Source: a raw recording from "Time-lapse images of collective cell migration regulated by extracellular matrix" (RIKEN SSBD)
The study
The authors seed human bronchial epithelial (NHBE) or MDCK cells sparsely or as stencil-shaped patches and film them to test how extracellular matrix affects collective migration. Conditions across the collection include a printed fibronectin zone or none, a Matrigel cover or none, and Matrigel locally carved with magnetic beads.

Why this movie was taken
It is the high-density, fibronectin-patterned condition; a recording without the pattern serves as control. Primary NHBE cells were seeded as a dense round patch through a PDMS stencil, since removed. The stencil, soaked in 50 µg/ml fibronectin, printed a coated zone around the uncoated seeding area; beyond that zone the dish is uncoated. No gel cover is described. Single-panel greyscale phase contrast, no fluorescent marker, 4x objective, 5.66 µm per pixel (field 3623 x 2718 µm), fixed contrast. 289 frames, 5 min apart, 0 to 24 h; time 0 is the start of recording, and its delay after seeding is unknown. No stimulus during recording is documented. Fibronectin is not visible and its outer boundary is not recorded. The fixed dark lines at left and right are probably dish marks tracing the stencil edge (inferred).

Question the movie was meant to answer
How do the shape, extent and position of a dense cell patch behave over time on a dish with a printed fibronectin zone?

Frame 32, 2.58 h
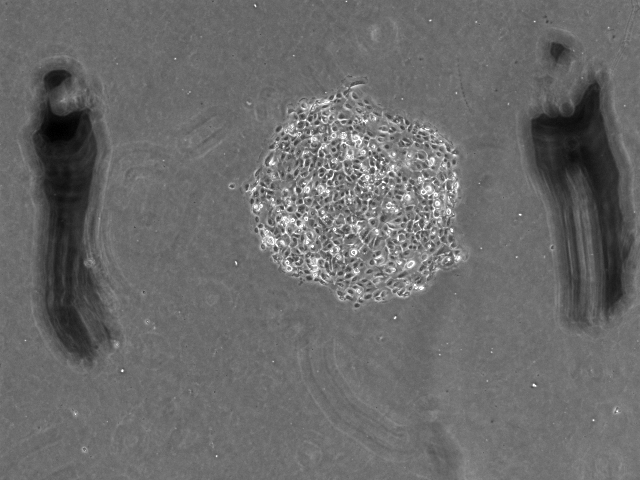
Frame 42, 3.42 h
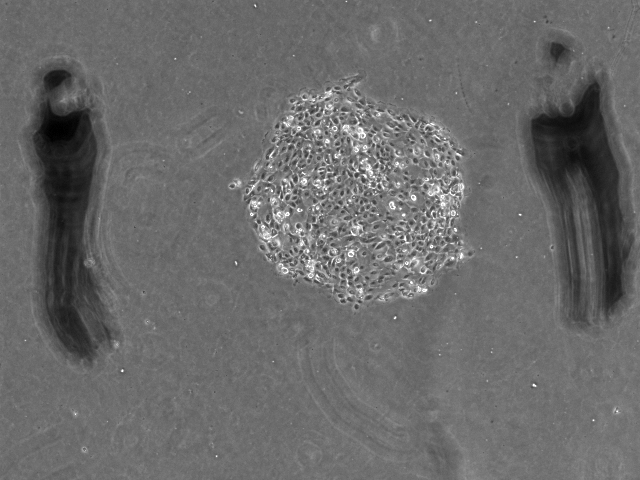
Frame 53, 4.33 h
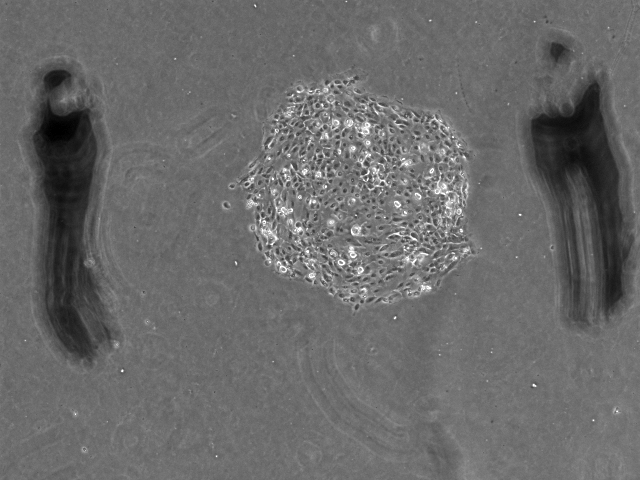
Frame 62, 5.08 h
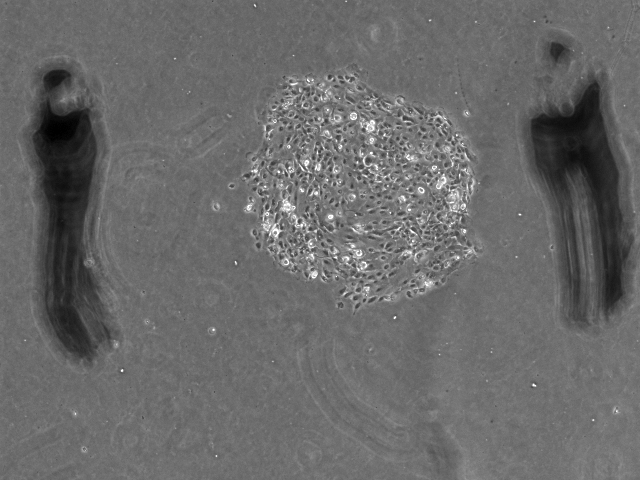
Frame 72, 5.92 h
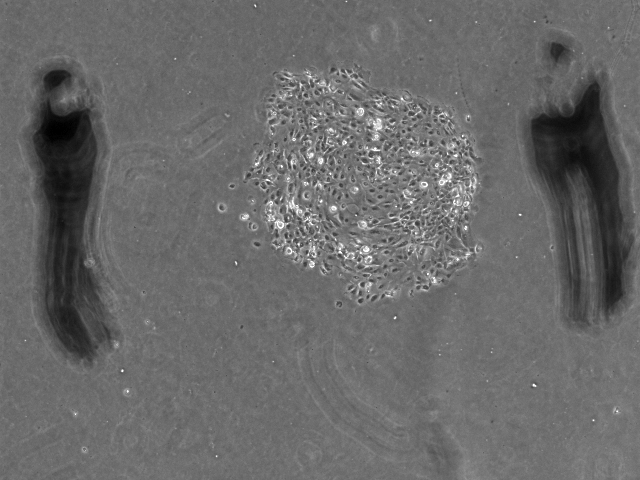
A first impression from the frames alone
Radial spreading switches to one patch-wide flow within about 1-1.5 h. Seen: at 3.42 h the patch is still expanding with different directions in different sectors. By 5.08 h cells from the lower border to the top all move up and to the right, and by 5.92 h the whole layer, over 1 mm across, moves at about 45 µm/h at nearly the same speed. Velocity is therefore correlated over the whole patch, although no cue was documented. Inference: polarity aligned across the island, perhaps as crowding relaxed and cells gained traction, like a flocking or unjamming transition. The unpatterned control also broke symmetry, so this may be intrinsic to the patch and need no fibronectin.

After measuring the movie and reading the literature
A spreading cell patch starts moving as one
In one film, a round patch of human airway cells first spread outward on all sides and then, over about two and a half hours, one side reversed so that the whole millimetre-wide layer slid in one direction; a second patch without printed fibronectin also came to move as one, in the opposite direction, but without the clean spreading phase.

What happens. A dense round patch of primary bronchial cells spreads radially for about two hours (polar order 0.13 at 1.5 h, outward motion on every side). The point of zero velocity then leaves the centre towards the lower-left. By 4.5 h polar order is 0.89, and at 6 h the layer moves up and right at 42 µm/h. Direction correlation at 900-1050 µm turns from -0.77 to +0.77. Background stays still, four window sizes agree, and cells left behind do not drift with the sheet. The observation stands, but the change is more gradual than stated: 10-90% in 2.55 h, with a steep part of about 1.2 h.

How often. This switch is one event in three movies. Patch-wide flow occurred in two of two dense round patches; the unpatterned one reached polar order 0.92 at 3 h, in the opposite direction, and lost it by 9 h. A larger, sparser patterned patch never ordered. Printed fibronectin is therefore not required. Nor is expansion, because the control ordered at nearly constant area.

How it changes. In the main patch, cells were already fast and locally aligned; what changed was the losing half. The N, NE and E rims kept their pace while the SW rim went from +30 to -60 µm/h between 3 and 5 h, and the outer 345 µm turned within about 0.2 h. The middle of the patch did speed up, however. The control differs: its reversal ran from the interior to the rim (1.6 to 2.8 h), and its speed and local alignment rose. Only a fast final flip of the rim is common to both. In both, the early net velocity already pointed near the final heading, securely in the control and only suggestively in the main movie.

What is inferred. A tug-of-war between rims fits the main patch best; alignment spreading through the sheet fits the control at least as well. Both may act. Force, polarity and adhesion were not measured, and a hidden gradient or thermal cue cannot be excluded with two dishes of unknown orientation.

Context. In the passages read, the source paper reports boundary crossing only. The nearest opened result is system-wide polar ordering in serum-triggered, confined HaCaT layers; bronchial cultures flock after growth factor, and free MDCK-type patches form vortices. A free, untreated patch passing from radial spreading to translation was not found in ten searches, which is weak evidence. Replicates in rotated dishes with traction measurement would settle the cause.

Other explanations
1. Polarity alignment (flocking) spreading through the sheet, with the rims following. Probability 0.25. For: the control's interior-first reversal and its rise in speed and local alignment. Against in the main movie: high local alignment and speed beforehand. It may act together with the tug-of-war.

2. Crowding relaxation or unjamming as the trigger (the reader's suggestion). Probability 0.1. For: main area rises 1.10 to 1.58 mm2 and bright texture falls 28% to 10% before full order. Against: the control orders at 1.21-1.30 mm2 with 28% bright texture at 3 h, and cells in the main patch were already fast.

3. External cue (thermal, evaporation, tilt, uneven coating). Probability 0.2, not excluded. For: both patches are biased from the first frames, and an uneven coating would be invisible. Against: headings of about 57° and 234°, and stray cells do not drift. But dish orientation is unknown, n = 2, and opposite headings lie on one axis.

4. Fibronectin print causes the ordering. Probability 0.05; the unpatterned patch orders too. It may affect the radial phase and the longer order (4.5-14 h against 3-6.5 h), but one movie each cannot show this.

5. Slow sloshing of a bounded sheet. Probability 0.15 for the control, whose mean velocity reverses to rightward at 9-12 h (about 12 µm/h), and 0.05 for the main movie, with no reversal in 24 h.

6. Drift, PIV averaging or contrast artefact. Below 0.02.

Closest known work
Nearest opened: PMC11023523 (Lång 2024), passages. Same: transition to system-wide polar order within 10 h, circular monolayer, reversal of polar direction over large distances. Differs: HaCaT in a confined well, serum trigger, ordering by vortex-antivortex annihilation. What is left as new: a free, untriggered bronchial patch whose starting state is radial spreading (1 event).

Others:
- PMC6131553 (Lång 2018), passages. Millimetre-scale polarised flow with Vicsek-like alignment; confluent, starved and serum-stimulated HaCaT sheets.
- PMC12866692 (2025), passages. Primary bronchial cultures flock; needs EGF or amphiregulin, air-liquid interface.
- PMC9371707 (2022), passages. Global sheet displacement after serum, confined.
- PMC7498264 (Heinrich 2020), passages. Freely expanding epithelial patches; symmetry broken by a tissue-wide vortex, no whole-patch translation in the passages read.
- PMC8786814 (2022), passages. Theory with one edge wetting and the other dewetting; needs a stiffness gradient and predicts no net motion on a uniform substrate.
- PMC7542457 (2020), not opened, abstract only. Triggered unjamming of primary bronchial cells.
- Recalled leads only, not found or read: Beaune 2018 'running spheroids'; Peyret 2019 sheet oscillations.

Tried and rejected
- Stage drift as the cause: mostly first hour, shared by all fixed regions, removed.
- PIV window or time-step bias: settings agree.
- Slow outward repolarisation front: not seen in the main movie, but seen in the control, so it is not rejected in general.
- Crowding relaxation as a requirement: the control orders at near-constant area.
- Seeding brightness as the initial bias: the front fifth is less bright in the control (0.30 against 0.40-0.41), but rear and front fifths are equal in the main movie (0.243 and 0.238), so inconclusive.
- My first claim that speed and local alignment do not rise: dropped as general, since both rise in the control.
- Speeds printed in a check are 3x too large; only its angles are used.

